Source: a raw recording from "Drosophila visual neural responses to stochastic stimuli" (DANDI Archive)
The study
The authors altered ion channel expression in single cell types of the fly motion-detection circuit and imaged neurons by two-photon microscopy in living flies viewing visual stimuli, to ask how input timing relates to the speed tuning of motion detection.

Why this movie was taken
It is one of many recordings, not chosen for what it shows, and may be uneventful. The fly is a female with RNAi against the calcium channel cacophony in CT1, an inhibitory input to T4. GCaMP6f in direction-selective T4 (light edges) and T5 (dark edges) neurons brightens as calcium rises. Left: fluorescence, fixed contrast. Right: dF/F against each pixel's 25th percentile in the clip (black -34.8%, white +543.4%). The clip covers 0 to 59.69 s of a longer session (raw frames 1-780 of 12762), four raw frames averaged per frame, about 0.31 s apart at the stated 13 Hz. The session included isolated bars, but the stimulus and its timing here are not stored. Scale unknown; orientation may be rotated or mirrored. Stored frames seem already motion-corrected; black margins and jumps can remain, and six raw frames were shifted back. Stripes or uniform flicker are probably stray stimulus light.

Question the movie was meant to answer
When and where does calcium change in T4 and T5 neurons during visual stimulation in a fly with this CT1 manipulation?

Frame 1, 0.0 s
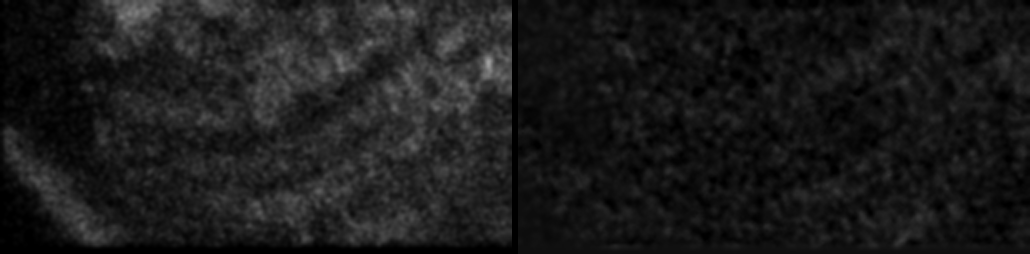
T4 and T5 are the fly's first strongly direction-selective neurons. From other work, T4 dendrites sample the innermost medulla layer and T5 dendrites the first lobula layer (PMC6338461), and both send axons to the lobula plate, where four stacked layers each collect cells tuned to one of four cardinal directions. Each cell compares inputs from neighbouring points in space that arrive with different delays. CT1, a single wide-field, probably GABAergic cell with nearly independent terminals, places one terminal per column in both dendritic layers and makes more synapses onto T5 than onto T4 (PMC6338461). Cacophony is the main presynaptic calcium channel, so knocking it down should weaken or retime CT1's output and could shift the speeds or directions that drive T5 as well as T4. This clip alone, with no stored stimulus record or control, cannot show that shift.

The neurons are near rest now. GCaMP6f outlines broad, curved bands of neuropil separated by dimmer seams, probably lobula plate layers of T4/T5 axon terminals, while the separate oblique strip at the edge may be a dendritic layer. The brighter patches probably reflect denser processes or more indicator, because dF/F is low and grainy across all of them. The close-up likewise shows only noise-level mottling, with no terminal or layer clearly raising its calcium.

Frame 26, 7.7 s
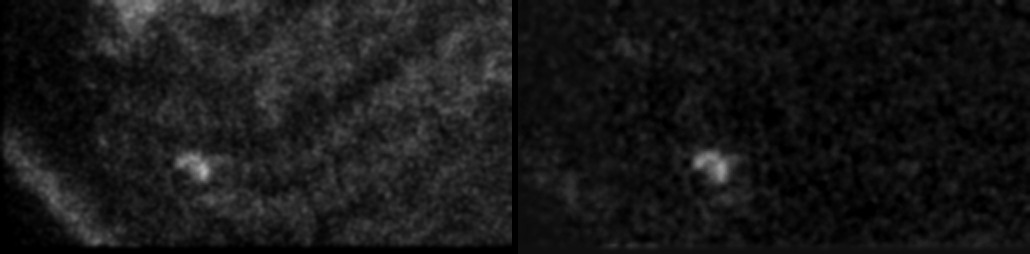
A small group of T4 or T5 processes has just raised its calcium while the surrounding tissue stays near rest. The response is a compact, two-lobed patch within one curved band, on the side nearer the oblique strip. It was absent at 6.8 s, faint at 7.1–7.4 s, and jumped within a single 0.3 s frame to more than three times baseline at 7.7 s. The neighbouring neuropil keeps its position, which argues against tissue movement as the cause.

If this is lobula plate, the patch is probably the axon terminals of one or a few neighbouring columns. Depolarisation there would open voltage-gated channels, and the calcium entering would drive transmitter release. Because the layers keep a map of visual space, an edge crossing a small part of the visual field would produce such a confined response, but spontaneous firing is also possible.

Two weaker events came earlier. At 0.3 s a patch of the upper band beside the dark seam brightened together with thin processes below it and faded within about a second, perhaps a response to something appearing on the display. From 2.5 s another band showed a faint local rise that peaked at 3.1 s and decayed slowly over the next two seconds. None of these can be attributed to the CT1 knockdown.

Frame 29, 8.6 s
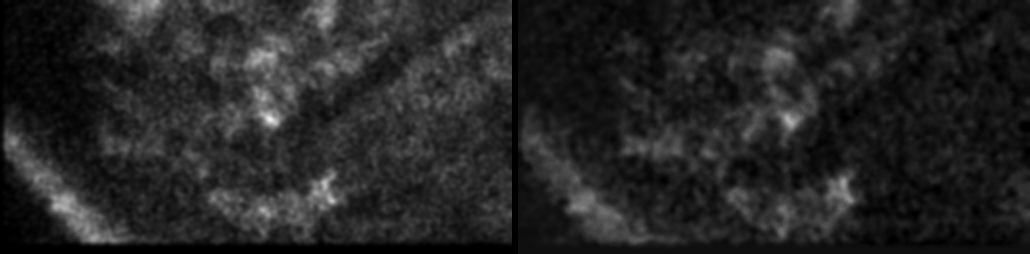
Calcium is now rising in many T4/T5 processes at once, so the isolated response has given way to a population response. The first patch lost about half its signal between 7.7 and 8.0 s, about as fast as GCaMP6f allows once calcium entry stops, and declined more slowly after that as its neighbours joined in. Over the same time the oblique strip brightened smoothly along its length, its upper end from 8.0 s and the rest by 8.3 s. By 8.6 s, clustered patches had appeared in the two curved bands nearer it, while the neuropil beyond the dark seam stayed near rest. That selectivity argues against stray stimulus light.

The strip's early, diffuse rise fits many overlapping dendrites receiving input before their terminals respond strongly, supporting the earlier guess that it is a dendritic layer. In the lower band activity spread along the arc, reaching its far end only at 8.6 s, as a moving edge would do across a map of visual space. If the bands are lobula plate layers, the quiet one may prefer another direction. Without the stored stimulus, both readings remain guesses.

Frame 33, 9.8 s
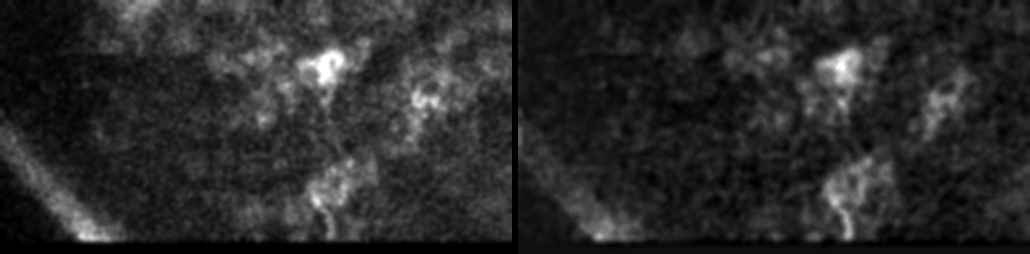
The wave of calcium is travelling through the T4/T5 map, with newly recruited processes overtaking those that led. In the upper band, the clusters bright at 8.6 s stop growing and then ease, while neighbours nearer the dark seam triple their signal by 8.9 s and keep climbing to 9.8 s. The lower band's activity withdraws to its far end and then extends slightly beyond it. Across the map, the centre of activity moves steadily away from the oblique strip. This orderly progress fits an edge or bar crossing the visual field, though no stored record confirms it.

The strip takes part in the same movement: its upper end dims while its lowest end stays strong or strengthens. Successive groups of dendrites in a retinotopic layer would behave in this way.

The neuropil beyond the seam now responds too, faintly at 9.5 s and as a ring-like cluster at 9.8 s. This weakens my suggestion that it prefers another direction; it may instead view a later part of the path, or respond to a bar's second edge.

Thin processes below both bright patches also carry calcium and are probably axons feeding these terminals. Some of their crispness at 9.8 s may reflect sharper focus after the blurred 9.5 s frame.

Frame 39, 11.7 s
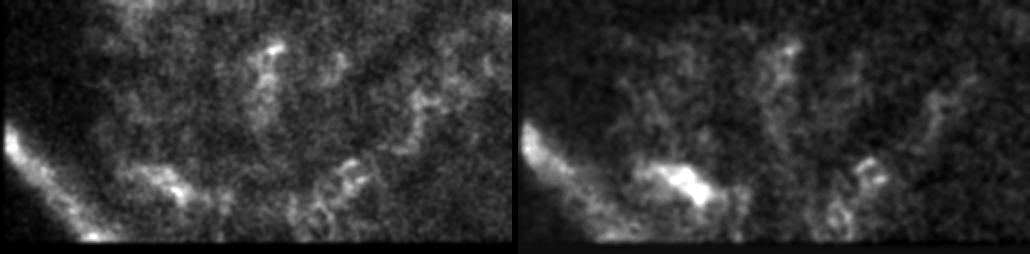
A second group of T4/T5 processes is now activating near the oblique strip while the earlier wave dies away. The old upper cluster fades through 11.4 s. The lower far patch peaks around 10.2 s and thins to small rings and strands, and weak activity extends along the neuropil beyond the seam.

The new response begins as a thin, beaded process, faint at 10.8 s and clear at 11.1 s, probably an axon. Beside it a patch of terminals appears at 11.1 s and becomes the strongest response by 11.4 s. It then extends toward that process by 11.7 s, when a column of the upper band also lights up. This recruitment of neighbours suggests another edge or bar sweeping the retinotopic map.

The strip's lower end rises first, from 10.8 to 11.1 s, together with or just before the patch, and its upper end follows strongly at 11.4–11.7 s. This keeps the dendritic reading open: different stretches of the strip would serve different columns, and activity now runs along it in the opposite direction to the first wave. Meanwhile the faint background outside the tissue has climbed evenly since about 8 s, nearly doubling. This is probably stray light from a brightening display. Light edges, which drive T4 (PMC5582866), are therefore a likely cause.

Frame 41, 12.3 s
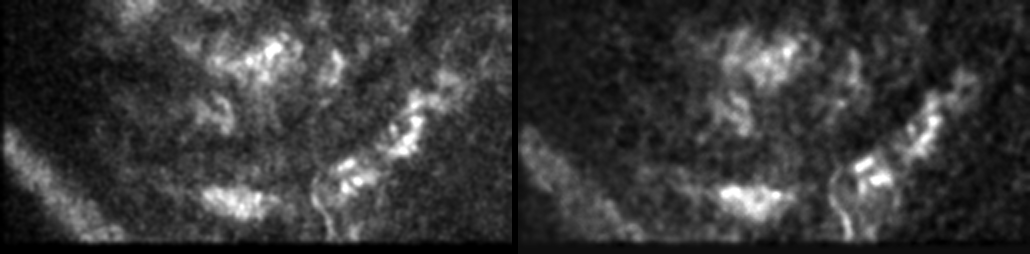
Calcium activity is sweeping along the lower band from one group of T4/T5 processes to the next, now away from the oblique strip. The patch that dominated at 11.7 s splits by 12.0 s into a fading near part and a brighter part farther along. By 12.3 s only the farther group is strong. Handover within about 0.6 s fits an edge crossing successive columns, with calcium falling behind it as GCaMP6f decays.

A second stretch rises at the same time. The ringed terminals at the band's far end strengthen by 12.0 s, and those beyond the seam follow strongly at 12.3 s. A curved process below the rings also brightens, supporting the earlier reading of such strands as axons. The upper band broadens from one column to a wide cluster, plus a hook-shaped process nearer the strip.

Two separated fronts suggest different layers, or more than one edge or bar. The strip dims as terminals strengthen, so it may lead these columns, but its dendritic identity remains unproven.

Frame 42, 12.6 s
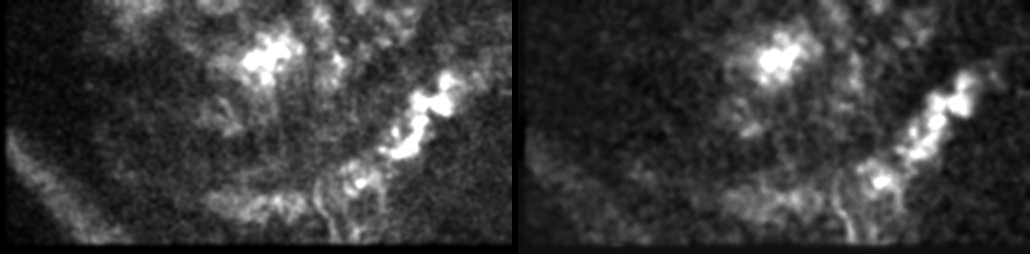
The two active stretches of T4/T5 processes are both handing calcium farther along the arc, away from the oblique strip. The lower-band patch loses about half its signal within one frame and spreads into a diffuse remnant, whose brighter parts now lie toward the band's far end. The far rings hold a similar total signal but lose their crisp outline, with one bright spot standing out, while the terminals beyond the seam become a strong, continuous chain of swellings. Simultaneous losses and gains argue against a focus change or stray light.

Halving within about 0.3 s suggests that drive to the near terminals had ended, leaving calcium to be cleared as GCaMP6f decays. The shared direction strengthens the moving-stimulus reading. The even background outside the tissue has risen since about 8 s and has not fallen, so two light edges, or two layers answering one, seem likelier than T4 and T5 answering a bar's opposite edges. This label cannot separate the cell types directly.

The upper band narrows to a compact, brighter cluster as its hook-shaped process fades, so drive there is concentrating on fewer columns. The strip dims further while the terminals beyond the seam strengthen, so its activity does not track theirs.

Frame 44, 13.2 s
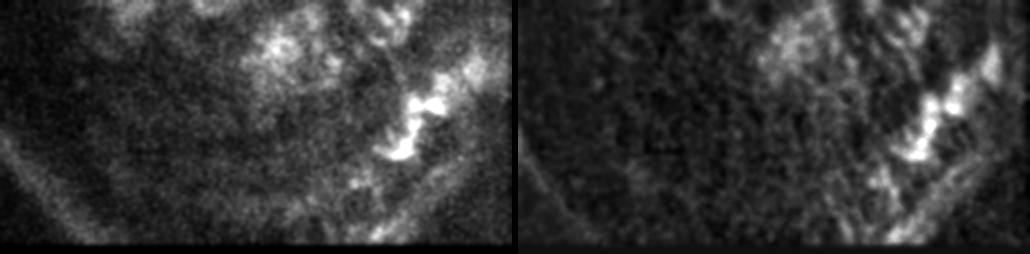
The T4/T5 terminals that led the last sweep are falling silent, while activity creeps outward along both the upper band and the neuropil beyond the seam. The upper cluster declines steadily to a diffuse, ring-containing remnant over about 0.6 s, but a curled group of terminals farther out along that band, close to the seam, nearly doubles its signal by 12.9 s and is still strong at 13.2 s. The lower-band remnant nearly vanishes, as expected when calcium entry stops and GCaMP6f decays. In the chain beyond the seam, the swellings near the far end dim as the next patch outward, faint at 12.9 s, brightens. Both regions therefore continue the earlier handover, though more slowly, so the probable moving edge may be nearing the end of this part of the map.

A smooth, oblique strip has appeared outside the chain, faint at 12.9 s and clear at 13.2 s. It could be a second dendritic layer on the other side of the lobula plate, since T4 and T5 have theirs in different neuropils. However, the tissue shifts by more than the width of a fine process over the same frames, and dF/F becomes streaky across the field. A change of plane may therefore have revealed it without any rise in calcium.

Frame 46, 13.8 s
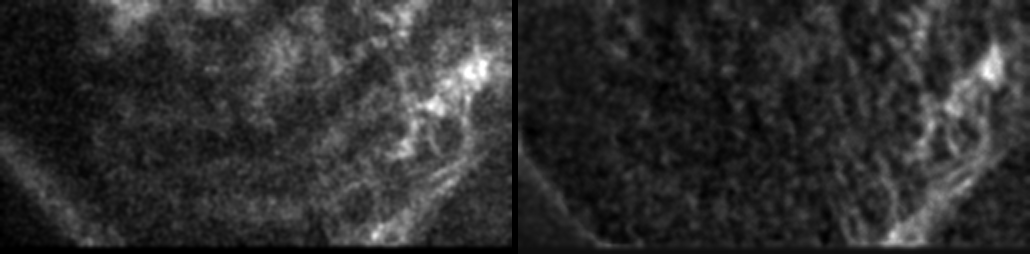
The handover beyond the seam is now reaching its outermost T4/T5 terminals, while the rest of the population returns toward rest. The chain's near swellings, dominant at 13.2 s, fade stepwise through 13.8 s. The outermost patch brightens by 13.5 s and holds, becoming the strongest terminal response. The upper cluster decays almost to background, and the curled group farther out along that band is fading too. Opposite changes within one chain argue against focus loss alone and fit drive moving to the last columns in view, with GCaMP6f decaying behind it.

From 13.5 s a thin, curved process runs from near the outer patch toward the outer strip, which now resolves into fine, roughly parallel fibres. At least part of that strip therefore looks like a fibre bundle rather than an evenly textured dendritic layer, probably T4/T5 axons feeding these terminals. The tissue stays displaced throughout, and the oblique strip on the opposite side appears narrowed and dim. A different plane is therefore the simpler explanation for the bundle's appearance, although calcium may also be rising in it.

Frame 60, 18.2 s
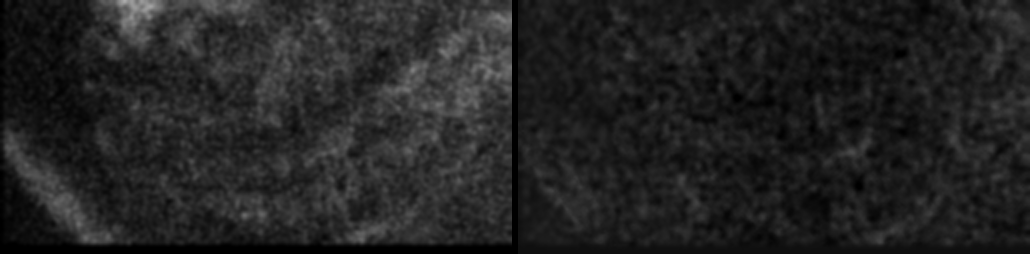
The T4/T5 population is returning to rest, with only a small late response along the way. The outermost terminals hold their signal until about 14.8 s and then decline, losing about half by 16.0 s, and the axon-like strands below them fade more gradually. By 18.2 s terminal responses are nearly gone. With no new front following, drive has probably ended, leaving GCaMP6f to decay as calcium is cleared.

Part of what remains by then is not calcium. The empty space outside the tissue is evenly brighter than it was before 8 s and holds that level from about 15 s, which points to stray light from a display that stays bright without a moving edge.

One small group of terminals just beyond the seam breaks the outward order. It appears by 14.2–14.5 s, is strongest at 14.8–15.1 s, and lingers faintly to 17.5 s. It may answer a later edge or fire spontaneously. A large tissue movement at 14.2–14.5 s, which cost part of the field's edge, could have helped expose it.

The outer fibre strip stays bright through 15.1 s, then fades as the tissue shifts back. Its brightness follows the displacement, so a change of plane explains most of it.

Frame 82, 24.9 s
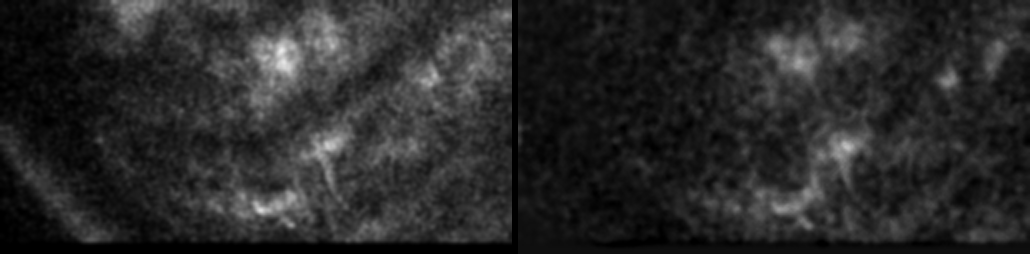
The T4/T5 population has left its lull: a few scattered terminals respond first, then calcium is handed outward through a series of groups. A small upper-band cluster is active from 19.4 to 20.3 s and quiet by 21.5 s, when faint spots appear beyond the seam. From 22.2 s another upper-band group beside the seam is active. These weak, separated responses follow no clear path, so they may be spontaneous or answer small local stimuli.

From 23.1 s an ordered sequence begins. A beaded row of lower-band terminals near the oblique strip peaks at 23.4 s, condenses to one spot by 23.7 s and then fades. The lower band farther along rises from 24.0 s, peaking at 24.6 s, as thin parallel processes leading up from it, probably axons, also fill with calcium. By 24.9 s the stalked terminal group just beyond the seam and clusters in the upper band are active. This outward handover fits an edge crossing the map.

The stray background, steady until about 20 s, is now falling, so the display is probably darkening and a dark edge, the stimulus for T5 (PMC5582866), is the likelier cause. The oblique strip stays at rest during this sequence, unlike in the earlier waves. That fits a strip made of T4 rather than T5 dendrites.

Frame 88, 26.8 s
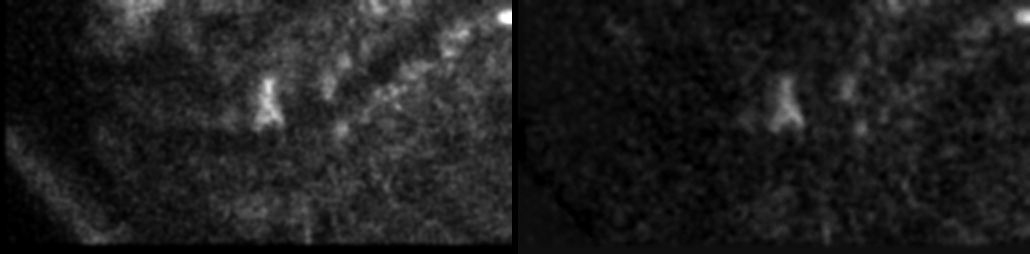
Calcium is passing through the upper band to a few T4/T5 terminals, then decaying. The broad clusters active at 24.9 s give way by 25.2 s to patches nearer the lower band, which condense by 25.8 s into one strong, forked structure, probably the terminal branches of one or a few columns. The lower band's far end and the stalked group fade meanwhile. The seam stays in place, so tissue displacement does not explain this handover.

The forked terminals fall to about half by 26.8 s. Their slower decline than the first patch's at 7.7–8.0 s may reflect weak continued drive or a larger calcium load. A neighbour beside the seam holds through 26.5 s, then fades. Beyond the seam, a spot at the edge of view stays strongly active from 25.5 s.

The stray background finishes falling by about 26 s, so this response has accompanied a darkening display and probably reflects T5. In support, neuropil in the corner of the field opposite the oblique strip brightens diffusely by about half, peaking near 25.8 s, while the strip itself stays at rest. T4 and T5 dendrites lie in separate neuropils, so the strip may be medulla with T4 dendrites and the corner lobula with T5 dendrites. Neither has been identified by a marker.

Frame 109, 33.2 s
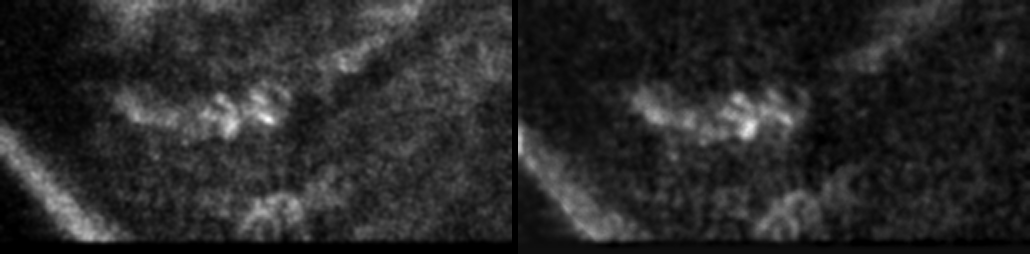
The T4/T5 population has passed through several seconds of sparse, weak activity and is now responding together again. The forked terminals are silent by 27.7 s, when the beaded row beyond the seam and a few thin, probably axonal processes carry modest calcium; their shared, brief appearance leaves a plane change possible. Weak activity flickers along the upper band from 28.9 to 31.1 s without a consistent direction. One isolated terminal below that band is brightest at 29.5 s, and one beyond the seam near the edge of view flashes at 30.5 s. These may be spontaneous or answer brief, local stimuli.

An ordered response starts at 32.0 s, when the end of the upper arc nearest the oblique strip activates. Calcium then spreads outward along the arc, through its middle by 32.6–32.9 s and its far part by 33.2 s, when a ring-like lower-band group and the row beside the seam join. Much of the neuropil beyond the seam stays quiet. That order fits a moving edge better than stray light.

The oblique strip rises from 32.3 s, strongly by 32.9 s. It therefore follows the first arc terminals but precedes those farther out, as dendrites serving successive columns would.

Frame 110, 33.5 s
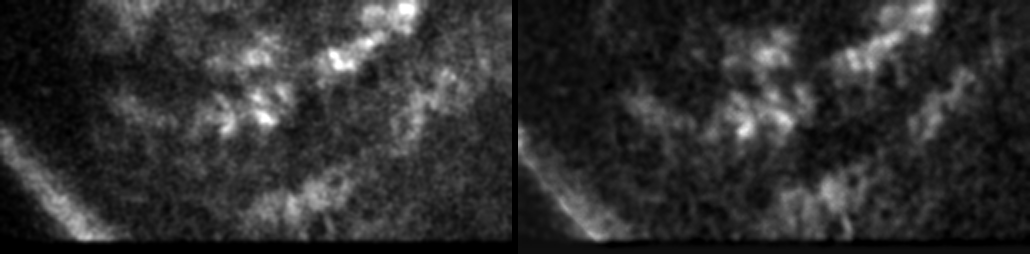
Calcium is spreading outward through the T4/T5 map, recruiting terminals farther from the oblique strip as those nearest it fall back. In the upper band, the end of the arc closest to the strip fades while the middle clusters persist. The row beside the seam, only faint at 33.2 s, now resolves into strongly active paired swellings, probably axonal boutons. The lower band's ring-like group gives way to a patch farther along the arc, and a separate stretch beyond that also rises.

These changes within about 0.3 s fit a moving edge reaching successive columns, much like the sweep at 12.3–12.6 s. However, the new responses are widely separated, so one narrow front is unlikely; different layers or several edges could be involved. A new cluster behind the upper arc, on the side away from the lower band, probably belongs to another layer.

The strip's dF/F eases as the terminals strengthen, consistent with, but not proving, dendritic activity that peaks earlier.

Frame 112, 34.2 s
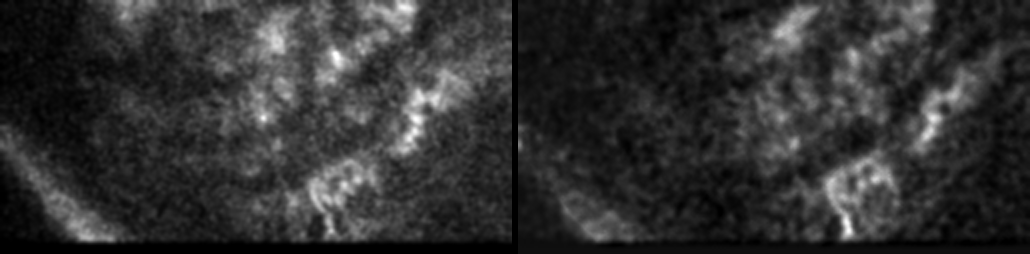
The sweep is moving on through the T4/T5 map, with calcium now concentrating in the terminals farthest from the oblique strip. The upper-band middle clusters weaken through 33.8 s and by 34.2 s are a diffuse remnant at roughly a third to two-thirds of their earlier signal, while the separate far stretch rises within one frame into a strong chain of swellings and holds. The row beside the seam peaks at 33.8 s, then fades. This staggered order fits a moving edge better than a general brightness change.

In the lower band, the diffuse part nearer the strip falls away as looped terminals beyond it activate, their arc widening by 34.2 s. A stalk below them brightens too, strengthening the reading of such processes as axons feeding terminals, though sharper focus may add crispness.

The cluster behind the upper arc also shifts activity outward, keeping its own path, as a separate layer might. The strip's dF/F falls again, so its drive has probably passed while the far terminals remain active. Outside the tissue the even background is climbing once more. The display is therefore probably brightening, as it did during the first waves, and light edges driving T4 are a likely cause.

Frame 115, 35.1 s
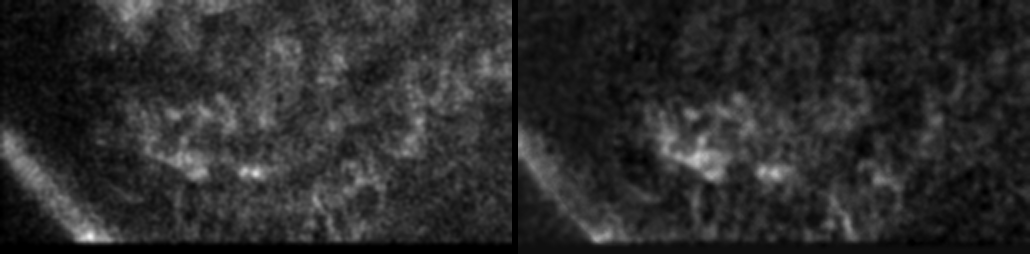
The T4/T5 activity has reversed course: calcium now moves through the map toward the oblique strip. The far chain and looped terminals fade from 34.5 s, with the stalk decaying last. Meanwhile clusters in the middle of the near bands rise at 34.5 s, hand over by 34.8 s to a forked group and a strong lower patch nearer the strip, and by 35.1 s activity fans out into an arc reaching closer still.

This fits a new edge moving the opposite way, which could engage a layer with the opposite preferred direction. Whether these terminals belong to a different layer from those in the outward sweep is uncertain. A compact pair of swellings farther back along the lower band brightens at 35.1 s, breaking the order; it may follow another edge.

The strip's dF/F climbs as the front approaches, as pooled dendrites might do, but its outer edge brightened first and faint strands appear below the bands, so slight tissue movement may contribute.

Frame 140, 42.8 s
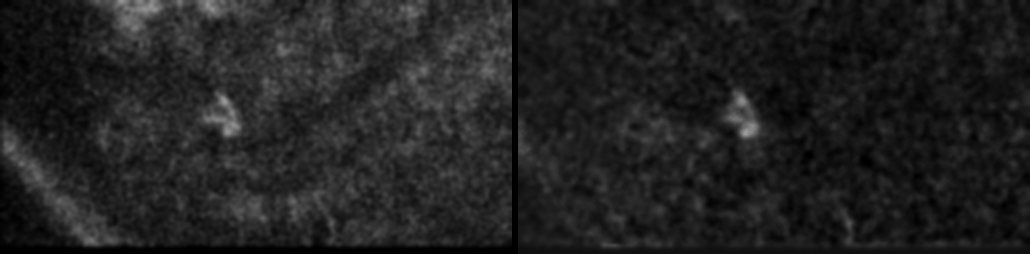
The sweep toward the oblique strip finishes and then gives way to sparse activity that narrows to one sustained terminal group. At 35.4–35.7 s calcium reaches the upper-band terminals nearest the strip, with a curved, probably axonal process beside them, and by 36.3 s the terminal clusters are silent. The strip peaks last, at 36.0–36.3 s, mostly toward its lower end, at about three times its resting level. It therefore trails these terminals and may serve columns farther along the path. A slight displacement sharpens its outer rim in dF/F, but it is too small to explain the whole rise.

A compact terminal beside the seam responds from 36.9 s, peaks at 37.5–37.8 s with a diffuse upper-band patch above it, and fades over the next few seconds. Two small upper-band groups appear at 38.2 s. One lapses almost to rest by 39.7 s, then returns as a forked structure that stays bright from 40.3 to 42.8 s while its neighbours quieten. GCaMP6f usually decays faster than this, so continued or repeated calcium entry is likely, from spontaneous firing or a local, lasting stimulus. Its shape recalls the forked terminals at 25.8 s, but identity is uncertain. The stray background is now high and steady, so a full-field edge is unlikely.

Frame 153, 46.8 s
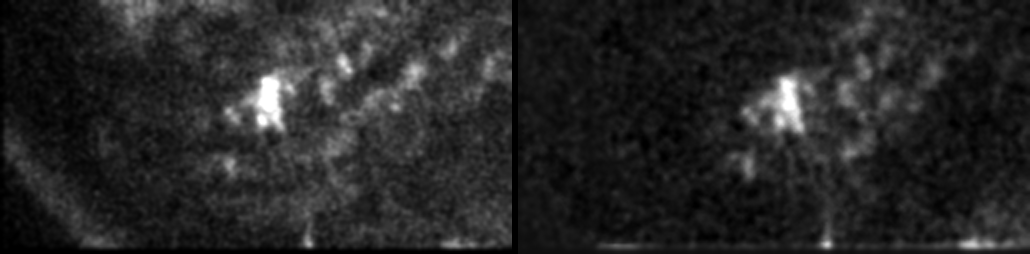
The T4/T5 population has switched from one lingering local response to a strong, widespread one. The forked terminals hold their calcium through 44.0 s, weaken by 44.6 s and are silent by 45.8 s, so calcium entry that probably kept renewing for about four seconds has stopped. A compact lower-band terminal is active from 44.3 s, peaks at 45.2 s and fades, perhaps a spontaneous or brief local response.

The new response begins farthest from the oblique strip. A beaded row beyond the seam rises at 45.8 s, an upper-band patch and the row nearest the seam follow at 46.2 s, and one upper-band cluster dominates from 46.5 s. By 46.8 s smaller groups on its strip side and in the lower band have joined. Thin processes below the cluster also gain dF/F, probably axons supplying terminals. This order runs toward the strip and fits another edge crossing the map.

The stray background starts falling at about 45.5 s, so a dark edge driving T5 is the likelier stimulus. The strip stays at rest while diffuse neuropil in the opposite corner nearly doubles by 46.8 s, as at 25–26 s. This again fits T4 dendrites in the strip and T5 dendrites in that corner, though no marker confirms either.

